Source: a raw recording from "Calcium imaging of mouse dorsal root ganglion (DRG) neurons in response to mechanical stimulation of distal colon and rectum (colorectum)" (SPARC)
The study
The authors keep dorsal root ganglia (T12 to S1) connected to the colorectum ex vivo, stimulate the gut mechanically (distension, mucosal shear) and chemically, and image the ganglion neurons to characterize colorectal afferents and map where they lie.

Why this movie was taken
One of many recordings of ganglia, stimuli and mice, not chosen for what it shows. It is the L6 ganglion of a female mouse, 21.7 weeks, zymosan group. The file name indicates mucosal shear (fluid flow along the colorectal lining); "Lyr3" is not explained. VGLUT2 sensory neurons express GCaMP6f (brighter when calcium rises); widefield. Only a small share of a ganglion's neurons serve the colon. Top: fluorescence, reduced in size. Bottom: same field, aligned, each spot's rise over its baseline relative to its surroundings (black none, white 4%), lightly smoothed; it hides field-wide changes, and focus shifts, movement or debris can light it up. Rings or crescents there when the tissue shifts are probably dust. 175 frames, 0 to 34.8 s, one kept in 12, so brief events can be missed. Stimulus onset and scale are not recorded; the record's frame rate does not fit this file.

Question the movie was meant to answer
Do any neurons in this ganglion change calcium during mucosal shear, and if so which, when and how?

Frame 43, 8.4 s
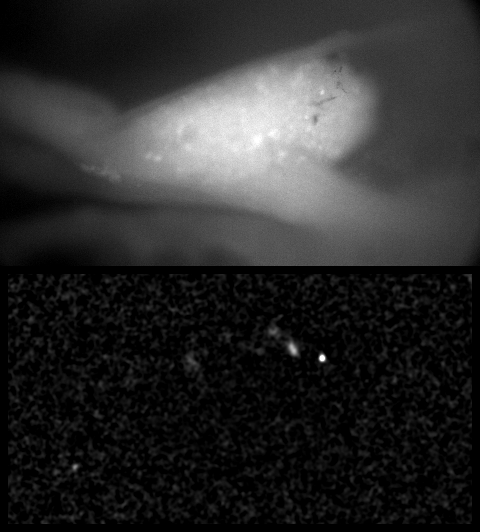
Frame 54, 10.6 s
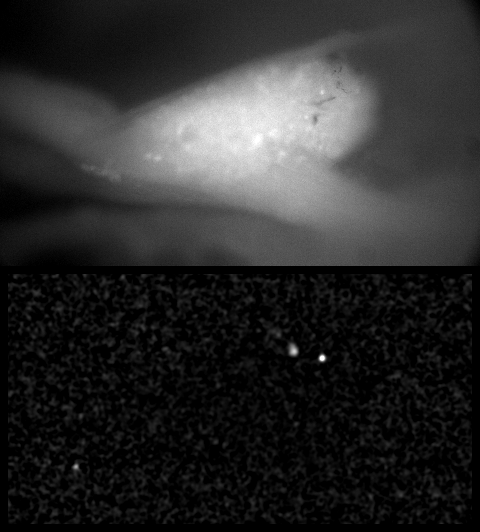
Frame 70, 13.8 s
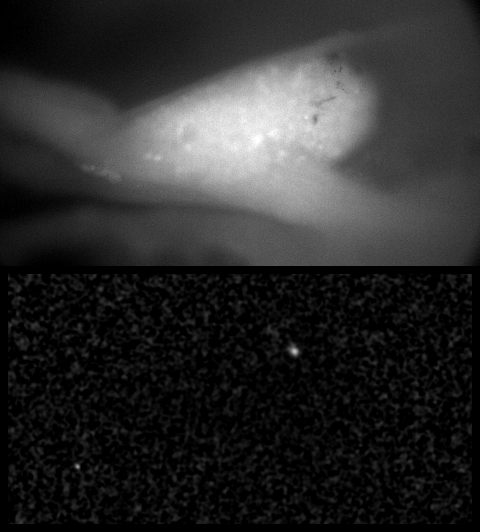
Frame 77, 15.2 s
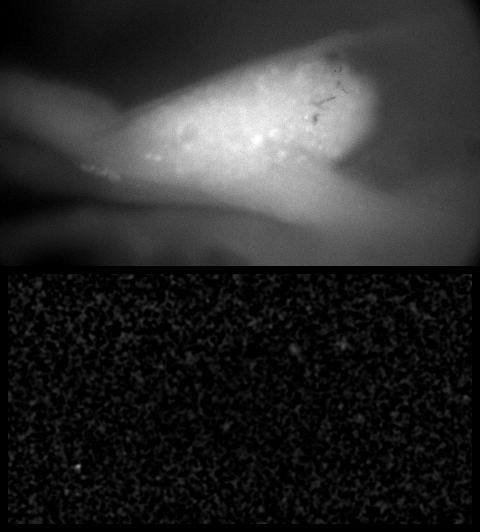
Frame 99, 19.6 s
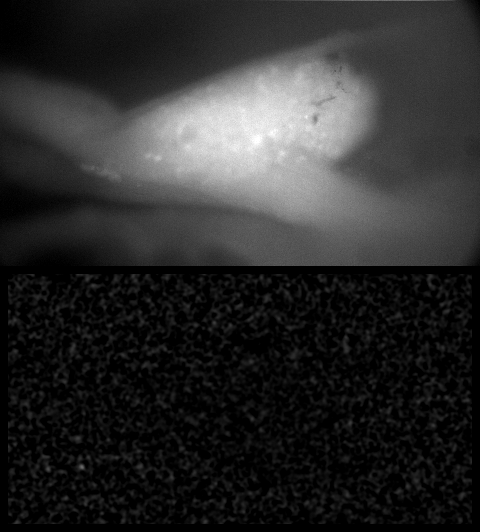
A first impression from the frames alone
A neuron discharges at a regular, slightly slowing interval while its peaks shrink. Seen: peaks near 9.6, 11.8, 13.6, 15.8 and 18.4 s, with calcium nearly at background between the later ones, generally weakening. Intervals are about 2.2, 1.8, 2.2 and 2.6 s. Inference: slow rhythmic bursting could come from pulsatile flow, a repeated gut contraction, or a membrane oscillation in a sensitized neuron. Other cells do not share the rhythm, so a drive common to all active neurons is less likely, although a local receptive field could be stretched alone. Five peaks are few, and the true frame rate is uncertain.

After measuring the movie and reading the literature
One gut neuron's response fades in separate pulses
In one recording, a sensory neuron that is active during both fluid flow and stretch of the mouse colon ends its response in separate calcium pulses about 2 to 3 seconds apart, but this spacing appears in none of five other recordings at the same spot, so a fixed rhythm is not supported and the cause of the pulses was not tested.

Untested first: the movie has no stimulus times, spikes, gut film or drugs, so the cause of the pulses cannot be shown. One test also came out partly against me: for exactly seven events, a train this even arises in only 1.7 to 2.6 % of simulated neurons whose firing simply slows. It is the evenest whole train of 18 traces with five or more events, which is also why it was noticed.

The cell is real. Position x294,y85 is active in all six recordings of this L6 ganglion that I examined, both shear and distension, and in one distension movie it fires in blocks that look like pressure steps. It therefore behaves like a mechanosensitive afferent; the authors' muscular-mucosal class is my inference. Identity across movies rests on position and matching images, weakest for Lyr1.

In the main movie it starts near 6.6 s, reaches a plateau, and breaks into separate transients, with peaks from 7.0 to 21.4 s. Seven of eight events exceed random quiet spots, motion is below a quarter pixel, and none of six neighbours shares the timing. The fading train is confirmed. The regular interval is only partly so: the first two listed peaks are ripples on the plateau, three events were left out, and unsmoothed peaks 0.4 to 0.8 s apart appear at a lenient threshold.

The strongest available test is the same position elsewhere. The slowing, shrinking, 2-s train appears in 0 of 5 other movies. In a second shear recording, intervals are 6.6, 1.6, 6.6 and 1.4 s, and its late events neither slow nor shrink. This counts against a fixed rhythm, and equally against simple adaptation as a rule, so I claim only irregular low-rate discharge after a driven response, at 70 %. A plateau followed by isolated events occurs at this position in 4 of 6 movies, 3 without the one with probable pressure steps.

Published calibration makes this ordinary. A single action potential gives a transient of about 1.3 s, and shear-evoked spikes are usually below 2 Hz and resolved singly; transients summate above 0.5 Hz. Mouse rectal endings under stretch discharge at a mean interval of 2.8 s with contraction blocked. The spacing therefore needs no special oscillator, though this does not exclude one.

A local gut contraction (15 %) remains open because the gut was not filmed; an intrinsic oscillation (7 %) is weakened by 0 of 5. Hydrostatic delivery makes a pump beat unlikely. Nothing can be said about zymosan from one animal. What is new is at most one moderately even train that did not repeat.

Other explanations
Local gut contraction or stretch of one receptive field: about 15 %, untested. For: whole-train regularity here; a contraction rhythm could differ between recordings; bladder afferents relate to smooth-muscle contraction. Against: 0 of 6 neighbours share the timing; no excess ganglion motion at 0.38-0.58 Hz (2 % of power against 7 % for flat), largest motion correlation 0.28. Ganglion motion is a poor proxy for the gut.

Intrinsic membrane oscillation, perhaps from sensitization: about 7 %, untested. For: CV 0.23 (lowest of 18), autocorrelation bump at 2.2 s but only 0.17. Against: 0 of 5 other movies keep the spacing, the first reader's own refutation test.

Pulsatile pump flow: about 1 %. Hydrostatic columns and valves are described.

Motion, focus, overlap or smoothing artefact: about 3 % for the late events; much likelier for the early 9.6/11.8 s 'peaks', which change with threshold and sub-sampling. About 4 % is left for causes not listed.

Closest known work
Nearest: PMC7991386 (opened in part). Same laboratory preparation and indicator; shear gives singly resolved transients below 2 Hz. Left over as new: only the moderate evenness of one train in one recording, which did not repeat.
PMC6513768 (opened in part): earlier ex vivo colorectum-DRG GCaMP6f study; transient per action potential, return to baseline in 1 to 2 s, summation above 0.5 Hz, few spikes over seconds of stimulus. No rhythm in the passages read.
PMC3791392 (opened in part): mouse rectal afferent endings under maintained stretch discharge at a mean interval of 2.8 s (shortest 1.4 s) with nifedipine and hexamethonium. Same organ and interval range; differs in nerve endings, stretch, Fluo-4, mucosa removed.
PMC5739434 (opened in part): rat bladder afferents and transient contractions; other organ.
PMC11017743 (opened in part): spontaneous DRG activity by GCaMP6s; no matching rhythm in the passages read.
PMC3081829 (not opened, start of abstract): oscillations in injured DRG neurons; a lead only.

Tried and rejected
Two-component NMF: late events stay on x294,y85; weak second component at x290,y80; not a clean separation. Deconvolution at 0.4 and 0.6 s: depends on penalty and kernel, spike counts not claimed. Automatic 25 % widths for 7.0, 13.6 and 15.8 s are meaningless because the walk runs through neighbouring events; only isolated late events used, and the 23.6 s width (2.0 s) is near noise. Autocorrelation: 2.2 s (0.17) and 4.2 s (0.13) here; 1.4 and 6.4 s in Lyr2 shear; 6.2 s in Lyr3 distension. Surrogates: five-event 7 to 11 %, longer trains 1.3 to 4 %; rates, kernel and amplitude were my choices. The survey of 62 traces uses automatic thresholds, repeats positions across movies, includes noisy 2 % spots and distension responses, and is a rough comparison only; its evenest runs (0.09, 0.13, 0.15) are all in distension movies, where pressure steps may set the timing.

Could preparation of the data have made it? The kept frames are 5 per second, so events over 1 s are not aliased but spikes closer than about 0.6 s merge; that and smoothing can create an apparent spacing on the plateau. They cannot create the isolated late events, which are in the raw panel. Image reduction may mix neighbouring cells early on. The full 2,100-frame file was not available.

